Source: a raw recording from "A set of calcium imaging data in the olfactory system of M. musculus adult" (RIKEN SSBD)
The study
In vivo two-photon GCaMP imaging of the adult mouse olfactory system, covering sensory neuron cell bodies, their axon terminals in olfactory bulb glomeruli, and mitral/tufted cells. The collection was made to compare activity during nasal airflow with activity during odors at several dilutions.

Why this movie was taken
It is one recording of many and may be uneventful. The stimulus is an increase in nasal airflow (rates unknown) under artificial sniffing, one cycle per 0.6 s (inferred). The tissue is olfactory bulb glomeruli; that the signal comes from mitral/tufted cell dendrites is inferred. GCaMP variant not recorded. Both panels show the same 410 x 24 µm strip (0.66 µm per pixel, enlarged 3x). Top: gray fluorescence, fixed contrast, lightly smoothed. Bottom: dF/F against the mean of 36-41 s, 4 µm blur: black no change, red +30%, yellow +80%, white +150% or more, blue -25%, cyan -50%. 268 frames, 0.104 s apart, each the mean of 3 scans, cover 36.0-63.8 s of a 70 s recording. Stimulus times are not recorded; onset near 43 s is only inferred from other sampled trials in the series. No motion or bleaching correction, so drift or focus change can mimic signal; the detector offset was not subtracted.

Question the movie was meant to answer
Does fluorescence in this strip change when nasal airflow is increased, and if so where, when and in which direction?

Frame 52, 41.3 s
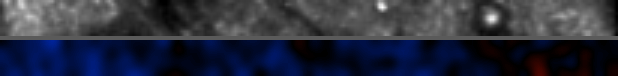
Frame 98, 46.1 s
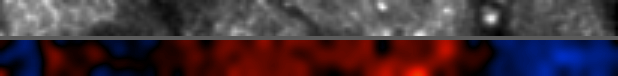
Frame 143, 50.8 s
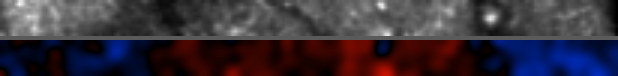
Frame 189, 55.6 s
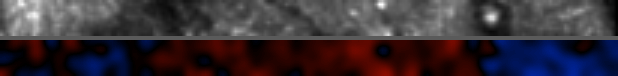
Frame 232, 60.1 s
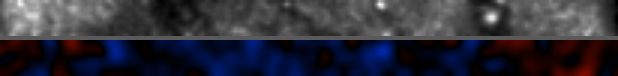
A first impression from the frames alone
One onset burst splits into a sustained and a purely transient response. Seen: near 43.8 s both regions rise together. By about 46-47 s the neuropil is back near reference, then swings around or slightly below it. The middle keeps a small plateau until about 56.0-56.4 s and then falls abruptly. Inference: stronger airflow probably drives many glomeruli at first. Receptor-specific adaptation or interneuron feedback then leaves only some tufts coding ongoing flow, so the strip would hold both an 'airflow changed' channel and an 'airflow is high' channel. Stimulus timing is not recorded.

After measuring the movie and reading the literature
Stronger airflow: lasting versus brief glomerular responses
In one recording, when air through a mouse's nose was apparently increased, a large patch of the olfactory bulb brightened for about 12 seconds, while another patch brightened with it but returned to baseline within about 3 seconds, and a third patch dimmed throughout.

What cannot be tested comes first: this is one airflow trial, with no repeat, no valve record, no reference channel and no control for odor in the air. And one measurement counts against the reading: left shifts by about 0.2 µm just as its response ends.

The first reader's observation is nevertheless there. Left, farthest from the ringed spot, and the middle brighten within about one frame of each other near 43.8-43.9 s. Over three sniffs left rises 24%, the middle 52-55%. From about 47 to 56 s no left column (0 of 9) stays raised, while every middle column does (20 of 20) and drops near 56.3 s (20 of 20). After motion correction these are 0 of 9, 20 of 20 and 19 of 20, and the plateau/onset ratios of the two areas do not overlap. Columns are neighbors in one strip, so this is spatial consistency, not replication. The division falls near the dark gap at x about 135-165; calling the territories glomeruli is inference.

Two details refine the account. Left still follows each 0.6 s sniff at its pre-onset amplitude, whereas modulation in midB stays about doubled until offset: left loses the extra response, not its rhythm. And a third area, beyond the ringed spot, is suppressed by about 16% (7 of 7 columns) and recovers when the middle falls. Left's dip below baseline is not secure: significant in 4 of 9 columns, but 1 of 9 after correction.

The split is not explained by a step in lateral motion at offset or by a linear trend, nor by spread of light, since left darkens in the benzaldehyde trial while midB more than doubles. Axial motion remains possible.

The interpretation is only partly supported. Adaptation fits the return of left's sniff modulation. Late inhibition cancelling continuing excitation is nearly as likely: left is strongly suppressed in the odor trial, and midB plus right traces explain about half of left's variance. Receptors, terminals and interneurons were not tested. The two-channel idea rests on one step in one trial, and left shows no significant off response.

The nearest paper I opened shows sustained, adapting and suppressive patterns side by side for odors, already in the glutamate input (PMC8059884). What is left as new is a presumed flow step as the stimulus. Odor-free flow is known to affect bulb output (PMC3027679). The probable source paper (Iwata et al. 2017, cited) could not be read and may plot this. I rate it a real, modestly interesting new case of a known kind.

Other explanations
1. Masked excitation (about 40% for mechanism). For: left is poorly fitted by midB alone (R2 0.06) or right alone (0.10), better by both (0.53); left is strongly suppressed in the benzaldehyde trial. Against: transient + box + trend fits better (R2 0.56-0.71, more parameters); no lasting rise in left's sniff modulation.
2. Drift or focus change (about 10% for the whole split). For: left's -0.21 µm y shift at 46-48 s. Against: the split survives lateral correction; no step at offset, where 20 of 20 middle columns drop (19 of 20 corrected); local contrast in left stays 0.118-0.129. Axial motion cannot be corrected here. Drift probably does explain much of left's dip below baseline.
3. Out-of-focus light from the middle (<5%): in the benzaldehyde trial midB rises +1.6 while left falls -0.3.
4. Odor carried by, or cleared with, the airflow rather than flow itself (about 25%, compatible with the main explanation): no control.
5. One continuum of decay rather than two classes (about 25%): too few glomeruli to decide. Plateau/onset ratios do not overlap between left and middle columns, but a few neighboring territories cannot establish classes. My earlier argument that midA fades by 53 s was wrong: that was one momentary dip, and midA is at +0.13 to +0.21 in cycles 16-20.
6. Blood-flow change: not excluded without a reference channel; onset within about one frame and sniff-locking argue against it (inference).

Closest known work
Nearest opened: PMC8059884 (passages read): glutamate and calcium imaging on mitral/tufted dendrites. Odorants give sustained, transient/adapting, facilitating and suppressive patterns that differ between glomeruli for the same odorant, closely matched before and after the synapse. Same: coexisting patterns across glomeruli. Left as new: the stimulus, a presumed flow step without added odor, seen in one trial.
PMC3027679 (passages read): rat, deodorized nasal flow at three rates; mitral/tufted mean rate was lower at low flow and not different between basal and high. Same: flow without odor affects bulb output. Differs: electrophysiology, separate flow conditions; no glomerular adapting/sustained split in the passages read.
PMC6597857 (passages read): clean-air inhalation excites some superficial tufted cells and phasically suppresses others. Differs: single inhalations.
PMC6397952 (passages read): mitral/tufted cells coding odor-concentration change. Differs: total flow held constant.
PMC7378796 (passages read): sniff-locking without odor, partly attributed to mechanosensation. Differs: no flow step in the passages read.
PMC4585128 (abstract only): habituation of glomerular responses after prolonged odor. Differs: odor.
PMC8691435 (abstract only): honey bee glomeruli respond to clean-air pulses. Differs: insect antennal mechanosensation.

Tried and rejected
Scattered light: rejected from opposite signs in the benzaldehyde trial. Motion step at offset: none above 0.07 µm. Lateral drift as the whole cause: split survives correction, though the dip below baseline mostly does not. Linear drift: split survives. Intensity offset ±0.02: plateau signs unchanged. Clipping: saturation 0.03%; black-clipped 0.25% at x 120-180 and 3.6% at the far right edge, 0 in the left and middle regions used. Repeated frames: none.
Averaging and excerpting: each frame is the mean of 3 scans; 5.75 frames per sniff still resolve the cycle, so neither this nor cycle averaging would produce a 9 s difference between areas (inference). My one-sniff smoothing did sharpen the apparent simultaneity of onset, now restated. The blur and dF/F colors were not used. The reference is only 36-41 s and the excerpt starts at 36 s, so earlier baseline is unknown.
Not found: loss of sniff-locking in left, where the same measure detects near-loss in the benzaldehyde trial (0.094 to 0.011-0.028); clear off response in left (t=1.5; 0 of 9 columns). First motion routine failed, replaced in a check. PMC4299258 is not open. Searches ran out at a check.

